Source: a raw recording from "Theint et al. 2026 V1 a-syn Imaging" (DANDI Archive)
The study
The authors inject primary visual cortex (V1) of Thy1-jRGECO1a mice with alpha-synuclein pre-formed fibrils, which seed aggregates like those in Lewy body dementias, or with a control solution, and image the awake mice through a cranial window over the following months, to ask how the pathology affects spontaneous and visually evoked neuronal activity.

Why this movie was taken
It is one of many recordings, not chosen for what it shows. The awake, head-fixed mouse faces a black screen, 2 months after injection; the file does not say which injection it had. Upper layers of V1 are imaged. jRGECO1a brightens in neurons and their processes when they fire; it does not report aggregates. Left: fluorescence. Right: rise above baseline (dF/F, 0% black to +91% white) in the same field, against each pixel's 30th percentile in this clip; faint flickering grain is photon noise. Pixels are 1.1 µm. The clip is an excerpt, 150 frames over 59.6 s, each averaging 4 raw frames (10 Hz), so about 0.4 s apart; faster events are blurred. Frames were rigidly aligned and smoothed; motion in depth remains and bleaching is uncorrected.

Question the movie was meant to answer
Which cells brighten without a visual stimulus, when, how often, and do any do so together?

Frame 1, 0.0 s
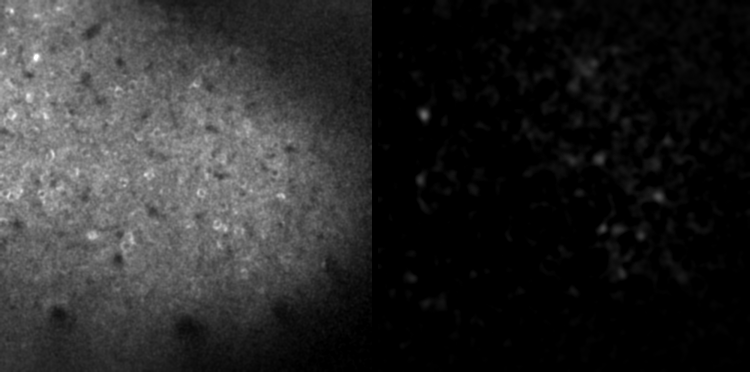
The system is a population of upper-layer neurons in the primary visual cortex of an awake mouse, embedded in a felt of dendrites and axons. Firing opens voltage-gated calcium channels, and calcium binding makes jRGECO1a brighten quickly. After activity stops, the signal halves in about 0.11–0.18 s in the published Thy1-jRGECO1a lines (PMC6181368) and 0.39 s with viral expression (PMC4846379), so each transient is a slowed trace of spikes. The Thy1 promoter drives expression mainly in pyramidal cells. Many somata appear as rings because the sensor fills cytoplasm around a dark nucleus; the haze between them is neuropil. The elongated dark gaps are probably blood vessels; the small round ones could be vessels or unlabelled cell bodies.

With a black screen, activity must come from recurrent circuits, thalamic input and behavioural state such as arousal or running. The study asks whether seeded alpha-synuclein changes this activity, but this animal's injection is unknown and aggregates are invisible here.

At this moment the network is mostly quiet. One soma-sized spot stands clearly above baseline, by about 35%, so one neuron is probably active or recovering from a burst; a single frame cannot say which. A few fainter spots may be weakly active cells or neuropil, while the grain in the dimmer tissue is largely photon noise. Nothing yet indicates a population-wide event.

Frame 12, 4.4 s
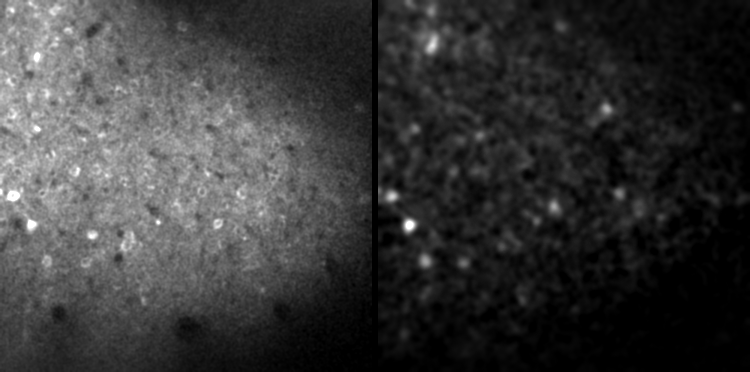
The network moves from scattered single-cell firing towards broader co-activity. The neuron active at the start was nearly back to baseline within 0.8 s, so that was a brief transient. Other neurons then brightened at different moments, each mostly fading before the next sampled frame, as expected when small, changing subsets fire short bursts. One soma seems to be weakly active repeatedly before a much stronger transient at 3.6 s, then fades by 4.4 s, so cells differ in how often they fire.

Now roughly eight to ten somata are up together, two neighbours strongly, and the neuropil around them is modestly raised. Shared recurrent or thalamic input, or a rise in arousal, could recruit cells this way, with the neuropil summing activity in many dendrites and axons. The neuropil rise is small, however, and a depth shift could contribute to it and bring new rings into focus. The brightest somata are more convincing as firing, but one frame does not establish synchrony.

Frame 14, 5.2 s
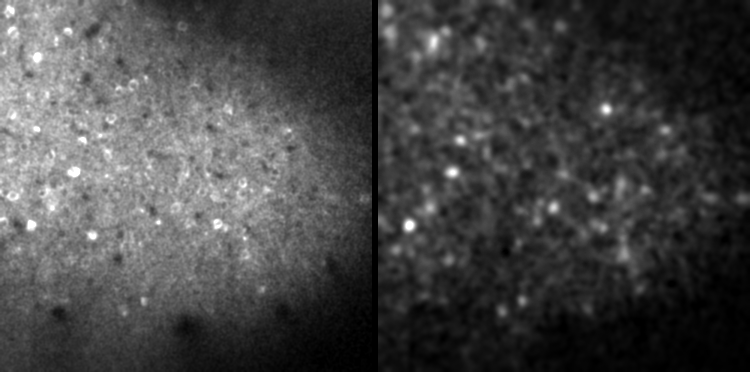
Co-activity broadens, but the participating neurons keep changing, so this looks more like overlapping bursts than one synchronous discharge. One of the strongest neurons from the last note stays near the top of the dF/F scale for the whole 0.8 s, which suggests continued spiking because a single brief burst should have begun to fade. Another, farther into the field, climbs at each step, probably as spikes add calcium faster than it is cleared. Two close neighbours rise together at 4.8 s, then one strengthens while the other fades. A further soma brightens sharply only at 5.2 s, by which time another, strong at 4.8 s, has dropped back.

The neuropil is now more widely and patchily raised, consistent with shared input or arousal engaging many dendrites and axons. Some rings also appear or vanish in the fluorescence, so tissue movement in depth may contribute; the sustained and climbing somata are the safer evidence of firing.

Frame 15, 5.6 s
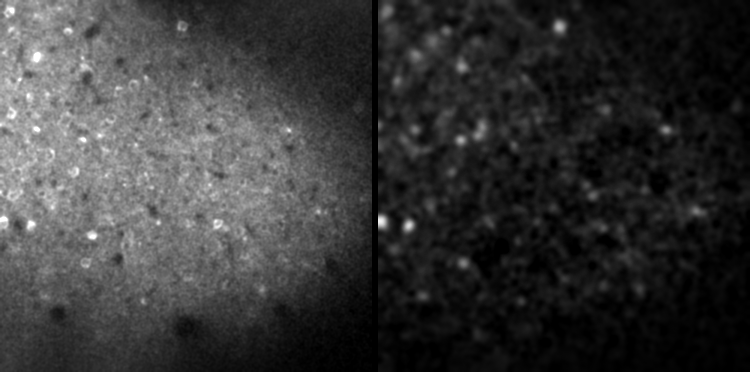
The broad co-activity subsides within one sampled interval, leaving fewer strongly active neurons over neuropil that is still above its usual level. Neuropil fluorescence drops from about 16% to 6% above its median, so the shared drive to dendrites and axons has probably eased. The fine texture of the tissue between cells, altered at 4.8 and 5.2 s, also returns towards normal, so movement in depth probably exaggerated both the peak and its fall.

Several strong somata drop out. One is still visible as a dim ring, so its fall probably reflects spiking stopping and calcium being cleared. Another, deeper in the field, nearly vanishes from the fluorescence. That speed does not itself demand movement, because in Thy1-jRGECO1a mice the signal halves in under 0.2 s (PMC6181368) and an inactive neuron can be nearly as dim as the neuropil around it.

Against this decline, one neuron is still about 70% above baseline, so it is firing or has only just stopped, while its close neighbour brightens strongly. A distant, isolated soma beside the dark tissue also rises. These staggered onsets again argue against a single synchronous discharge.

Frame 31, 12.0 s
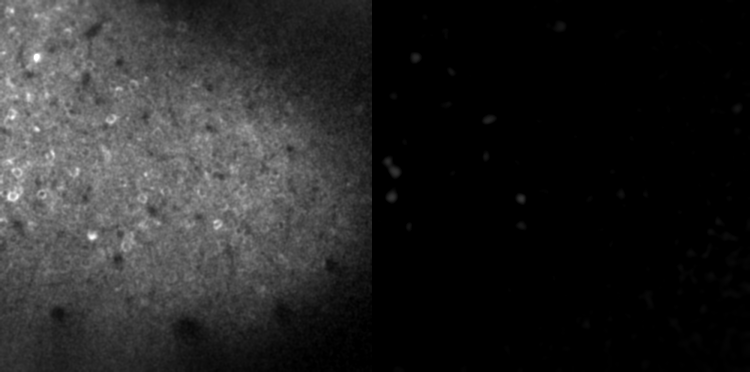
The network passes through another wave of shifting co-activity that peaks at 9.2 s, recovers briefly, then falls unusually quiet. At 7.2–7.6 s a few nearby neurons brighten together, one to the top of the scale; by 8.8 s that cell has faded, while a neighbour that was weak is strong. At 9.2 s neuropil reaches about 12% above its median and about sixteen somata stand out from their surroundings at once. Shared input with staggered recruitment would explain this, although the tissue texture also shifts slightly at the peak. Neuropil is lower again by 10.0 s.

Individual neurons fire repeatedly. One of the strong pair at 5.6 s is quiet at 6.8 and 7.6 s, near maximum at 9.2–9.6 s and again at 10.8 s. A neuron at the field edge is bright from 6.4 to 7.6 s, weak at 8.8 s and bright again at 10.0 s.

At 12.0 s the neuropil drops within one interval to about 11% below its median, almost equally across the tissue. The vanished grain only shows that the tissue is below baseline. The texture between cells is unchanged and resting somata keep most of their excess brightness, so a pause in dendritic and axonal activity is more likely than a focus shift.

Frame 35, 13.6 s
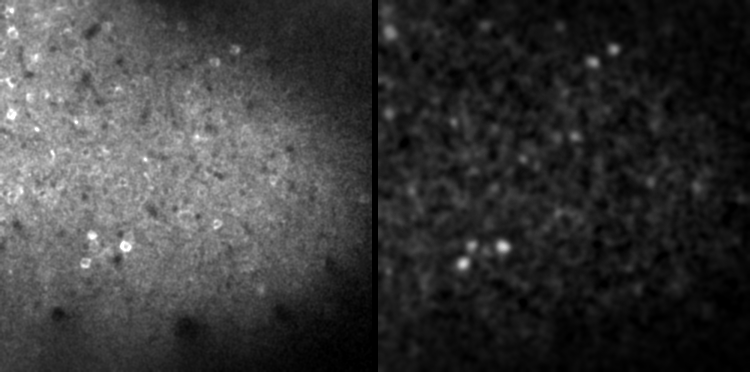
The network comes out of its quiet spell, with a small local group firing before the wider tissue recovers. Three neighbouring neurons brighten modestly together at 12.4 s, then diverge: one leads at 12.8 s, another at 13.2 s, and by 13.6 s the first and third are strong while the second is moderate. Such clustered but uneven activity would fit shared local input with each cell spiking on its own schedule. Another neuron stays active from 12.4 to 13.2 s, enough for repeated spiking, so the population was not silent while neuropil lay about 5% or more below its usual level.

At 13.6 s two adjacent neurons beside the dark tissue brighten together, and neuropil jumps to about 8% above its median. Renewed common drive or arousal could do this. However, several rings vanish in the same step, including that sustained neuron's, the new pair's rings appear, and the tissue texture changes in part of the field. A depth shift therefore probably contributes to this rise and to the pair's joint brightening.

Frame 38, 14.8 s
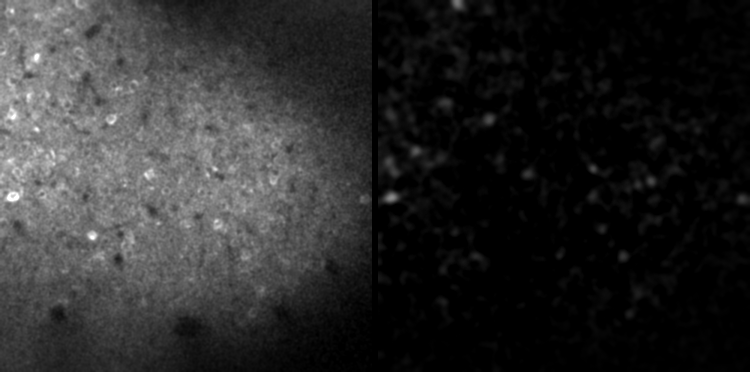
The local group stops firing and activity passes to other neurons, as the network sinks towards another low point. Of the three neighbours active at 13.6 s, one returns to baseline by 14.0 s while the other two weaken, and all are near baseline by 14.4 s. A compact soma lying just beside the first, about a cell's width away, is bright in raw fluorescence before, during and after this episode and does not join it. Its steady brightness probably reflects sensor that no longer responds, abundant sensor or high resting calcium rather than a burst.

As the group fades, another neuron peaks at 14.0 s, remains strong at 14.4 s and is faint by 14.8 s, as expected when a brief burst ends and calcium is cleared. A distant neuron rises with it but has dropped sharply by 14.4 s, and its ring is lost, which clearance or movement could explain. A neuron at the field edge is clearly raised at 14.8 s.

Neuropil falls in steps to slightly below its usual level, so common drive has probably eased.

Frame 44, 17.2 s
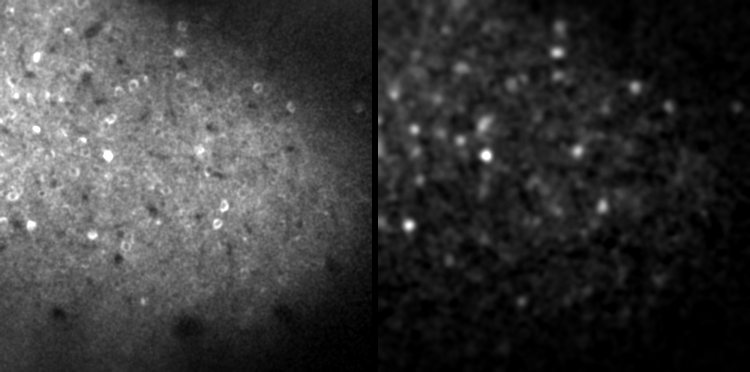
The network falls to another low, then recovers into a new wave of co-activity. At 15.6 s the tissue is about 11% below its median almost uniformly, matching the 12.0 s low. Its texture is unchanged, so a depth shift is unlikely and quiet dendrites and axons are the simpler reading. At 16.0 s neuropil rises across the tissue with only faint somata, as input reaching dendrites and axons before many cells fire would produce.

Individual neurons then build up. One is weak at 16.4 s and strong at both 16.8 and 17.2 s, as repeated spiking would produce. Another is moderate at 16.4 s, weaker at 16.8 s and near the top of the scale at 17.2 s; a third, farther into the field, dips and recovers with it, suggesting shared drive. Others active at 16.4 s have dropped out.

By 17.2 s about fourteen somata stand out from their surroundings. Neuropil is up by about 15% on one side of the field but only 4–5% on the other, so the drive is regional. The overall texture is unchanged apart from one patch, so much of this co-activity is probably firing, although new rings towards the dark tissue could still be a local shift.

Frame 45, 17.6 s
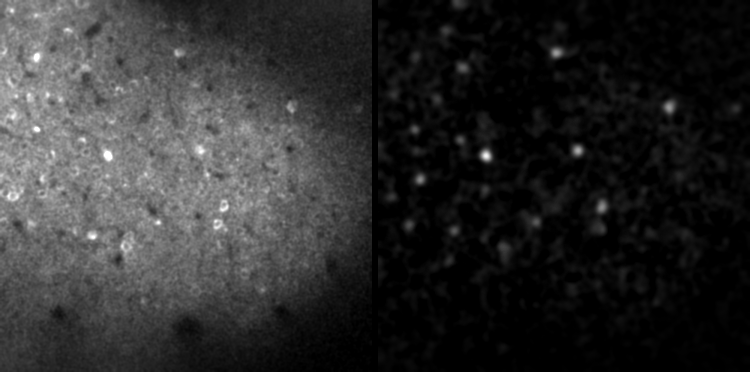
The wave of co-activity contracts after 17.2 s, leaving a smaller set of active neurons as the neuropil falls back towards baseline. Common drive has probably eased, but individual cells do not follow it equally. Of the two strongest neurons, one stays near the top of the dF/F scale, which needs continued spiking because this sensor should clear much of a single burst within 0.4 s. The other drops from nearly 90% to about 25% above baseline within the same interval. In Thy1-jRGECO1a lines the signal halves in 0.11–0.18 s after activity ends (PMC6181368), so that fall fits a burst that simply stopped.

Several rings vanish elsewhere, including an elongated active soma just beside the persistent neuron and one near the dark tissue. The tissue texture between cells stays the same, so these too are probably cells falling silent, though a small local shift cannot be excluded. Against the decline, a neuron near the dark tissue rises slightly with its ring still in focus, and another towards the field edge strengthens. These opposing changes favour separate firing histories over simultaneous shutdown.

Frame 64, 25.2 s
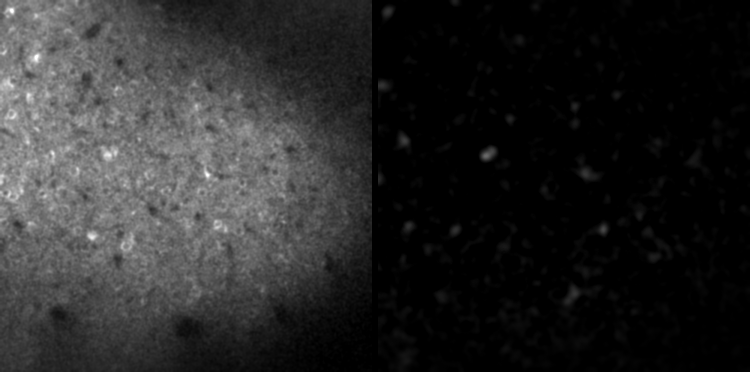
The network fires a short burst at 19.2–19.6 s, drops to its lowest point so far, then stays sparse. The neuron that had been near the top of the scale falls to about 20% by 18.0 s, so its burst has ended; it fires again, at about 60%, at 19.2–19.6 s. At the same time an edge neuron is at the top of the scale, and a neighbour joins it at 19.6 s. By 20.0 s only the edge neuron is still strong, and it fades by 20.4 s.

At 20.4 s neuropil lies about 14% below its median everywhere and remains well below it to 21.2 s, with hardly any soma active. The tissue texture is unchanged at the lowest point, so this is probably a real pause in input as well as firing. At 22.0 s neuropil rises by about 5% and two adjacent neurons brighten moderately, one of which was also active at 18.8 s. At 22.8 s the neuropil is patchy with no strong soma, so local dendrites and axons may receive input without making cells here spike.

The clearest later firing is one neuron whose ring is in focus at 22.8, 24.0 and 25.2 s but is brightest at 24.0 s, against falling neuropil. The 25.2 s signal is elongated and may span two touching cells.

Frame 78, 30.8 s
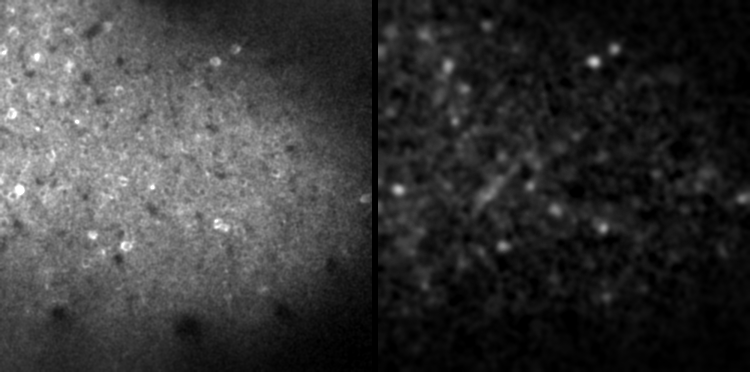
The network runs through a few single-cell bursts, nearly falls silent, then jumps into broad co-activity. One neuron brightens at 27.2 s and is back to a faint signal by 27.6 s. An edge neuron peaks at 27.6 s, near the top of the scale, is still strong at 28.0 s and weak from 28.4 s, as expected when a short burst ends and calcium is cleared. Another near it is strong only at 27.6 s. By 30.0 s few somata stand out and neuropil is near baseline.

At 30.4 s neuropil rises within one interval to about 6% above its median and stays there at 30.8 s, when about eight somata stand out, perhaps through arousal or shared recurrent drive. However, two neighbours beside the dark tissue and a neuron at the far edge gain rings absent at 30.0 s. A long streak also appears, broad for one dendrite; it could be a vessel's shadow leaving focus. The texture of the tissue itself changes in most of the field at 30.8 s, so a depth shift probably contributes heavily. A similar pair emerged at 13.6 s with the same kind of change, so their joint brightening is weak evidence of paired firing.

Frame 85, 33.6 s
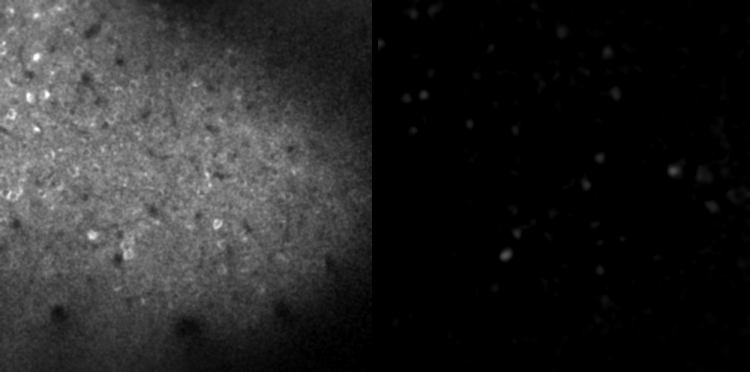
The network sustains its co-activity through two surges of neuropil signal, at 31.2 and 32.4 s, then runs down to another low point. The clearest firing is one member of a touching pair of neurons: it is moderate at 30.8 s, strong at 31.2 s, near the top of the scale at 31.6 s, moderate at 32.0 s and faint by 32.8 s. Its partner stays in focus without a matching rise, so this is probably several spikes in one cell followed by calcium clearance.

Two neighbours mid-field brighten together at 31.2 s and hold their level at 31.6 s even as neuropil falls, which suggests shared input. Another neuron, weak but still visible at 31.2 and 31.6 s, is strong at 32.0 s and weaker by 32.4 s. The second surge, about 9% above the neuropil median at 32.4 s, recruits yet other somata, so each surge engages a partly different set; the tissue texture is altered in both, so movement contributes.

Neuropil falls sharply by 32.8 s and lies about 8% below its median by 33.6 s. The texture is normal again there, so this low is more likely a lull in input than a focus shift. The streak has nearly gone by 31.2 s, which fits a brief movement.

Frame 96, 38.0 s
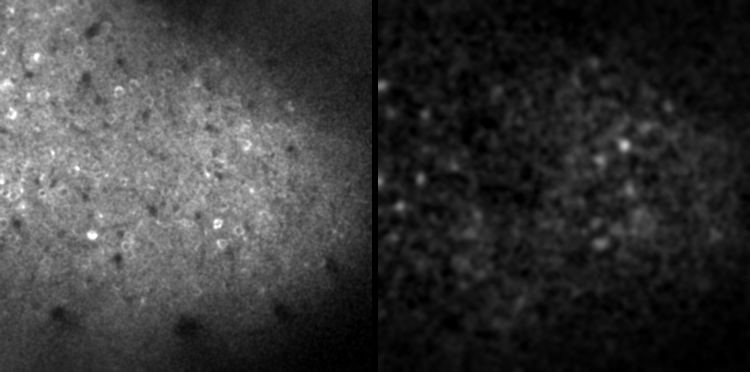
The network rises out of the 33.6 s low twice, with a near-silent spell between. At 34.4 s neuropil rises and several somata brighten. The strongest is one member of a touching pair, near the top of the dF/F scale. It dips at 34.8 s as the whole field falls for one frame, then is strong again at 35.2 and 35.6 s, when the signal extends over its partner, which may also be firing. By 36.0 s both are near baseline with their rings still in focus, so this is credible repeated bursting followed by calcium clearance.

Few somata stand out at 36.0 and 36.4 s, and at 36.8 s the neuropil drops to about 11% below its median across the tissue for a single frame, with no cell active. It then climbs from 37.2 to 38.0 s, as returning common drive or arousal might produce. One neuron strengthens over these frames, from about 55% to 70%, and by 38.0 s several neurons on its side of the field are moderately active amid raised neuropil, while another bright cell from 37.2 s has faded. This regional bias would fit shared local input, and the tissue texture stays steady through the climb.

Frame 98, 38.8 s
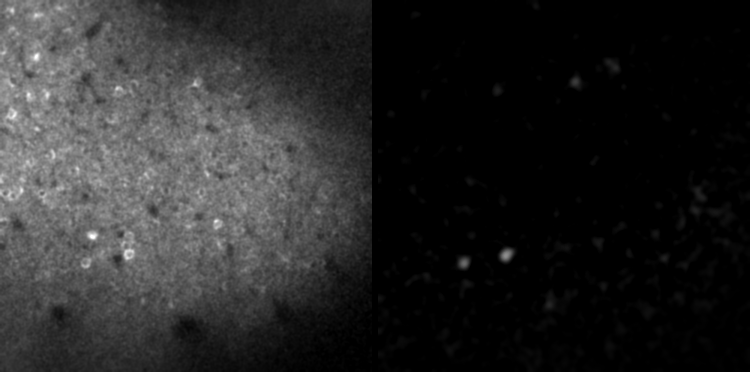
The network's co-activity collapses in two steps over 0.8 s, leaving a couple of clearly bright neurons. Neuropil is already near baseline at 38.4 s. By 38.8 s it is 8–9% below its median in one half of the tissue but only 4–5% in the dimmer half, so common drive has probably eased unevenly. The tissue texture is unchanged, which makes a focus shift a poor explanation for this low. The strongest neuron at 38.0 s fades to about 20% within 0.4 s and to baseline in the next step, quick but within the reach of this sensor if its spiking stopped.

The best evidence of firing is a neuron whose ring stays in focus throughout: it brightens at 38.4 s, against falling neuropil, and is faint by 38.8 s, as a brief burst would be. Another neuron, the partner in the touching pair active at 34.4–35.6 s, is at about half of full scale or more at both 38.4 and 38.8 s, and a nearby one joins at 38.8 s. Their rings emerge as they brighten. Repeated spiking or local co-firing is possible, since an inactive cell can be too dim to see, but a small local shift could do the same.

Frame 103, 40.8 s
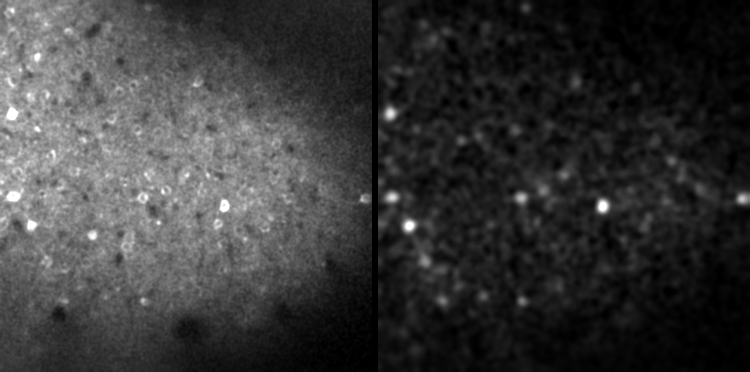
The network recovers from the 38.8 s low through changing groups of active neurons, ending in a burst shared by several separated cells. The two neurons bright at 38.8 s have weakened by 39.2 s, when a different one brightens for a single frame. At 39.6 s, neuropil and many somata rise, mostly on one side of the field, but this subsides by 40.4 s; the tissue texture shifts slightly at 39.6 s, so brief regional drive and movement may both contribute.

The firmest firing is in one mid-field neuron: it climbs through 39.6 and 40.0 s to the top of the dF/F scale at 40.4 and 40.8 s. Its close neighbour stays in focus without a matching rise, so sustained spiking is more likely than movement.

By 40.8 s, three neurons toward one edge, a mid-field cell and one at the far edge are also bright, perhaps recruited by shared input, and neuropil is about 7% above its median. One of the three was active at 39.6 s and had faded by 40.4 s, so it is probably bursting again. Texture between cells is close to normal at 40.8 s, so this co-activity is better supported than that at 30.8 s.

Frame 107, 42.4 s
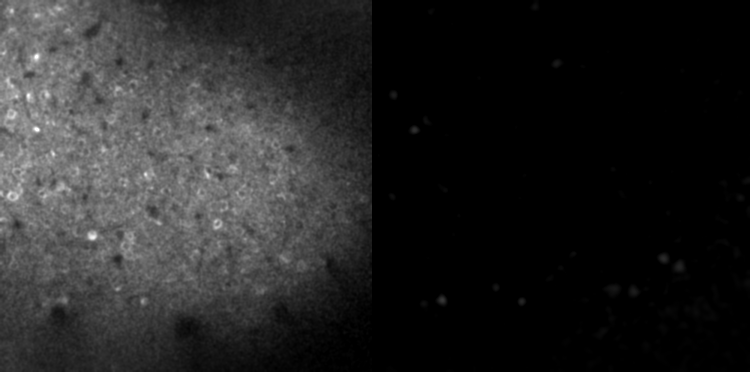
The shared burst lasts one more interval, with neuropil peaking at 41.2 s about 9% above its median, then breaks up into cells stopping at different times before another low. The strong mid-field neuron falls to about half its signal by 41.2 s and is weak by 41.6 s, although its ring and its neighbour's stay in focus and neuropil rises, so its spiking has probably stopped. One of the three edge neurons is back near baseline in the same step, its ring still visible. Another instead climbs to the top of the dF/F scale at 41.2 and 41.6 s, is moderate at 42.0 s and near baseline by 42.4 s. Its ring remains in focus, so this is credible sustained firing followed by calcium clearance. The third stays high to 41.6 s and is faint by 42.0 s. The 40.8 s co-activity was therefore overlapping bursts with separate endings.

Neuropil falls from 41.6 s to about 11% below its median everywhere by 42.4 s, probably as shared drive eases. The tissue texture is unchanged throughout, so there is no sign that a focus shift made this low.

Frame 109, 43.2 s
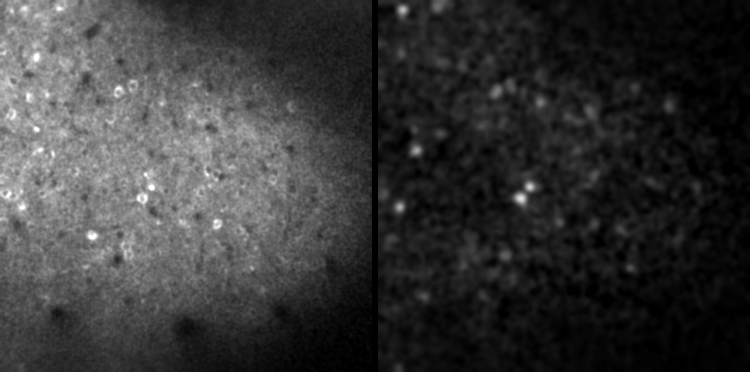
The network climbs out of the 42.4 s low, with a small mid-field group brightening before the neuropil rises generally. At 42.8 s two nearby neurons are up while neuropil recovers only patchily, mainly on one side of the field. By 43.2 s one of them has strengthened to about three quarters above baseline, as continued spiking would produce, and a third, closer neighbour has brightened beside it. The other has weakened but is still visible in raw fluorescence; as it was also visible at 42.4 s, it is the firmest case of a brief rise. Shared input could recruit such neighbours while each keeps its own schedule.

By 43.2 s neuropil is about 6% above its median across most of the tissue, perhaps as common drive or arousal returns. The strengthening cell, its new partner and two somata towards the field edge gain clear outlines as they brighten. That alone does not prove a depth shift, because a resting cell can be nearly as dim as the neuropil and becomes visible when it fires. The texture of the tissue between cells is the same at 42.4, 42.8 and 43.2 s, so this group is probably firing.

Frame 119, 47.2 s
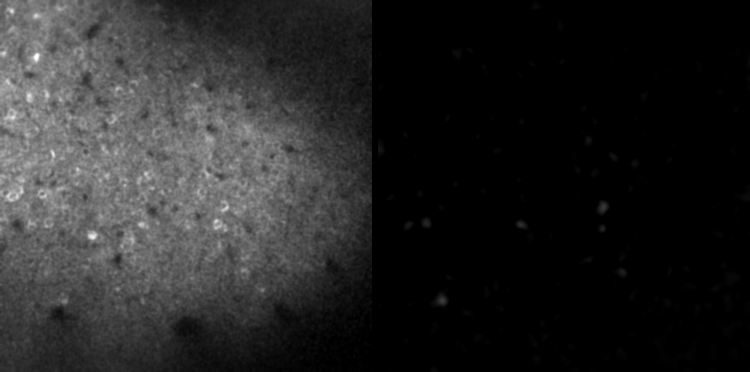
The network runs down through small handovers between neurons to another low. The two mid-field neurons strong at 43.2 s are weak by 44.0 s, as expected once firing ends. An edge neuron peaks near the top of the scale at 43.6 s. A close neighbour of the mid-field pair is strong at 44.0 s, weak at 44.4 s, moderate again at 45.2 and 46.0 s, then near baseline by 46.4 s. Its soma stays visible, so repeated short bursts are likely.

Toward the field edge, two nearby neurons overlap unequally: one leads at 46.0 s while its partner is weak, then the partner nears the top of the dF/F scale at 46.4 s as the first fades. They may share input but spike separately. At 46.8 s the mid-field neuron that burst at 40.4 s fires again, to about 80%, and fades by 47.2 s.

Neuropil recovers weakly at 44.4–44.8 s, then falls to about 8% below its median by 47.2 s, with only faint somata left. The tissue texture is unchanged, so drive has probably eased; this low is shallower than those at 20.4 or 42.4 s.

